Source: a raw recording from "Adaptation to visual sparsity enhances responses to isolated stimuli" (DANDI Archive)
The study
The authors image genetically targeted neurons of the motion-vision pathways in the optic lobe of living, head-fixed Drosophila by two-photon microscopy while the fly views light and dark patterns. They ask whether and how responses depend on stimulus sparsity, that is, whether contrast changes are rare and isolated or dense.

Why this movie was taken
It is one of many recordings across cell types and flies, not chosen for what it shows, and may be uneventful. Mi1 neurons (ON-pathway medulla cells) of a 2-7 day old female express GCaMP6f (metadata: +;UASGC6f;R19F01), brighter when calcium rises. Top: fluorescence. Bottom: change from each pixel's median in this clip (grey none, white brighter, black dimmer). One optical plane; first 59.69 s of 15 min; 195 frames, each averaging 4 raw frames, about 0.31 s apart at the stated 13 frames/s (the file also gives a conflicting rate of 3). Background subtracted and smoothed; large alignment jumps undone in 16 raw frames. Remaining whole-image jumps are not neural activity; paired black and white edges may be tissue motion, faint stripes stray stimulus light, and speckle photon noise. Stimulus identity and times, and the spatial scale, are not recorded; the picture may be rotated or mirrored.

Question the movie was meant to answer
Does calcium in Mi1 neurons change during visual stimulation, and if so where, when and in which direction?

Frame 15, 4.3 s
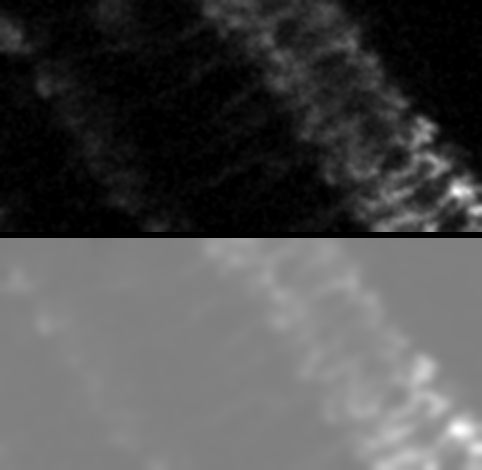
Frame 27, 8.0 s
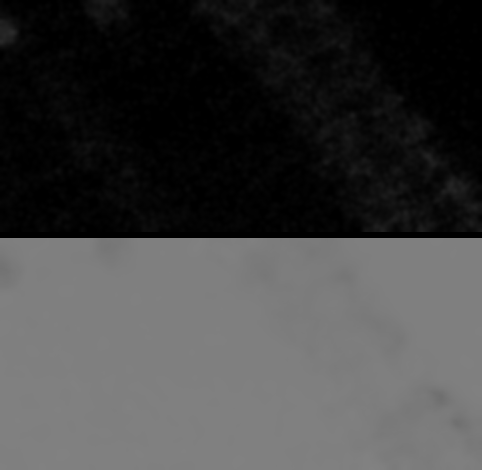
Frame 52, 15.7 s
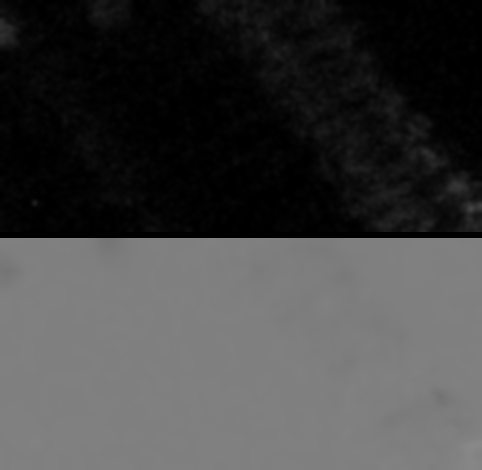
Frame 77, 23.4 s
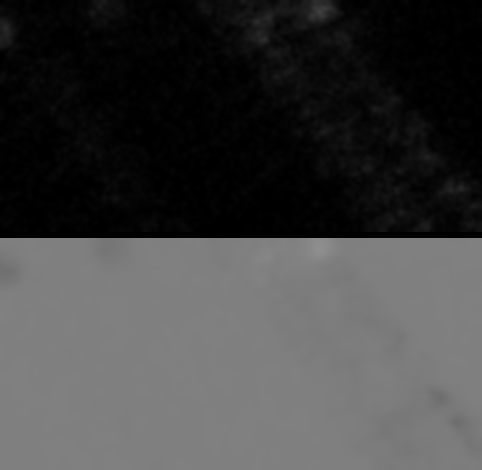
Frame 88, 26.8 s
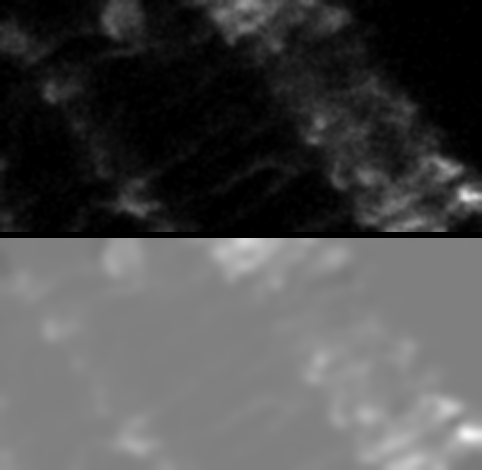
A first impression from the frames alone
Middle columns respond more strongly when active as a bounded group than during population-wide rises. Seen: in the first population-wide rise (4.3-4.9 s) the middle is among the dimmer parts of the band. At 28.9, 38.2, 47.7-48.0 and 54.8 s the same arbors are among the brightest, clearly above their level in the later wide-field rises (15.1, 16.9 s), while neighbours are quiet or weak. Inference: wide-field drive may recruit surround inhibition or normalisation that limits each column, and spatially restricted brightening may escape it. That bears directly on the sparsity question. Established: Mi1 and its inputs have been reported to have surround or gain-control properties. Caveats: later stimuli may have had higher local contrast, and refocusing during tissue shifts may add gain, though 28.9 and 47.7 s look comparatively stable.

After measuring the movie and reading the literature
Local bursts are phases of a travelling response
In one fly, a middle patch of visual neurons that seemed to glow more when active alone was one phase of four responses crossing the row in alternating order, and in one of the four it glowed more while its neighbours were also active.

The deciding test cannot be run: stimulus times and contrast are not recorded, so contrast-matched local and full-field steps cannot be compared. Surround inhibition is therefore untested, not excluded.

Mi1 cells sit one per column in the fly medulla, so a row of arbors maps visual space. The first reader saw a middle group of columns glow more in a bounded patch than when the whole row lit up, and suggested escape from wide-field inhibition. In this one fly the brightness difference is real: in 4 of 4 later events the bounded middle (688-1078) exceeds all 7 early wide rises (282-444).

But that contrast mixes two epochs. The broad phases of the same later events also exceed all 7 rises, again in 4 of 4 events (650-1235), and both flanks also rise more in the later epoch. Within events the whole middle is near equal bounded or broad in two, larger bounded in one and larger broad in one.

Some measurements go the other way. The central core of the group is 1.3-1.4 times larger when bounded in 3 of 4 events; the fourth is reversed. The middle also has the largest later-to-early ratio. Residual calcium clouds two of these four comparisons, and columns may be only partly stimulated while the flanks respond. A modest surround effect thus remains possible.

The timing says what the patches are. Flashes reach middle and flanks together, while in the later events the middle lags by 0.48-1.08 s in two and leads by 0.61-0.93 s in two, in both independent halves of the band. Agreement between halves is moderate (0.45-0.75). I infer a bright moving pattern crossing in alternating directions. A Tm3 fly has the same timetable, but neither it nor another Mi1 fly shows clean reversal, so the reversal is counted in one fly. In that second Mi1 fly a region was about as bright with distant neighbours active as alone, in 3 of 3 usable events, perhaps at a plateau.

Lateral motion barely changes the values, and saturation is negligible. Averaging four raw frames could shave up to a third from a brief flash (simulation), exaggerating but not creating the contrast. Axial focus within this single plane and the remaining 14 minutes were not examined.

Inhibition limiting Mi1 flash responses is already in print: C2 silencing raises the flash peak (PMC13211874). The source abstract does not make this comparison; the paper was not found. The interpretation is not supported as stated; an ordinary retinotopic response at one phase is the better account, about 90% for a travelling response and 75% for epoch difference as main cause.

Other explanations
Release from surround inhibition or normalisation: for, middle ratio is highest in the band and core is 1.3-1.4 times larger when bounded in 3 of 4 events; full-field flash versus moving edge does change surround history. Against, event 4 reversed, whole middle near equal in events 1 and 3, no loss in a second Mi1 fly in 3 of 3 comparisons. A partial contribution about 25%; main cause about 15%.
Edge not optimally over the middle in broad phases (the middle answers only partly, by receptive-field position): for, the middle is out of phase with flanks, would produce the 1.3-1.4 ratio without inhibition; untested without stimulus.
Focus or tissue shift: lateral shift excluded by registration; axial focus untested. 3%.
Frame averaging: simulated 4-frame averaging keeps 66-79% of a brief flash peak in the worst phase, so could exaggerate the contrast up to about 1.5 times, not 2-3.
Adaptation, arousal or spontaneous gain change: flash 1 exceeds 2-7, but later events exceed flash 1 in the middle and flanks; minor, untested.

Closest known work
PMC13211874 (opened, passages), nearest: GCaMP6f in Mi1, full-field flashes; silencing GABAergic C2 raises the Mi1 flash peak; cites inhibitory centre-surround of medulla neurons. Same: cell, indicator, inhibition limiting flash response. Differs: known stimuli and silencing; in the passages read, no bounded-versus-broad comparison in Mi1.
PMC6845231 (opened, passages): Mi1 and Tm3 flash responses; T4/T5 hardly respond to full-field flashes due to surround inhibition. Differs: surround claim concerns T4/T5.
PMC11450186 (opened, passages): pooled divisive luminance gain control in Tm1/Tm9. Differs: OFF pathway.
PMC8371135 (opened, passages): centre-surround and flash responses in Tm9. Differs: OFF pathway.
PMC10752861: not opened; abstract only, normalisation model.
Left as new: nothing established; the Mi1 versus Tm3 ratio is a lead.

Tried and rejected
Lateral motion, saturation and averaging as the main cause. Negative dependence on activity elsewhere: none in the middle, positive in top (0.30) and low (0.42), a check. Tm3 event latency maps do not mirror cleanly (-0.82 to 0.76) and the second Mi1 fly's four events correlate 0.55-0.90 without reversal, so the reversing order is counted in one fly only. The first independent-halves test returned no value because of empty bins and was rerun. Two other Mi1 clips unsuitable. All 10 literature searches were used without finding the source text.

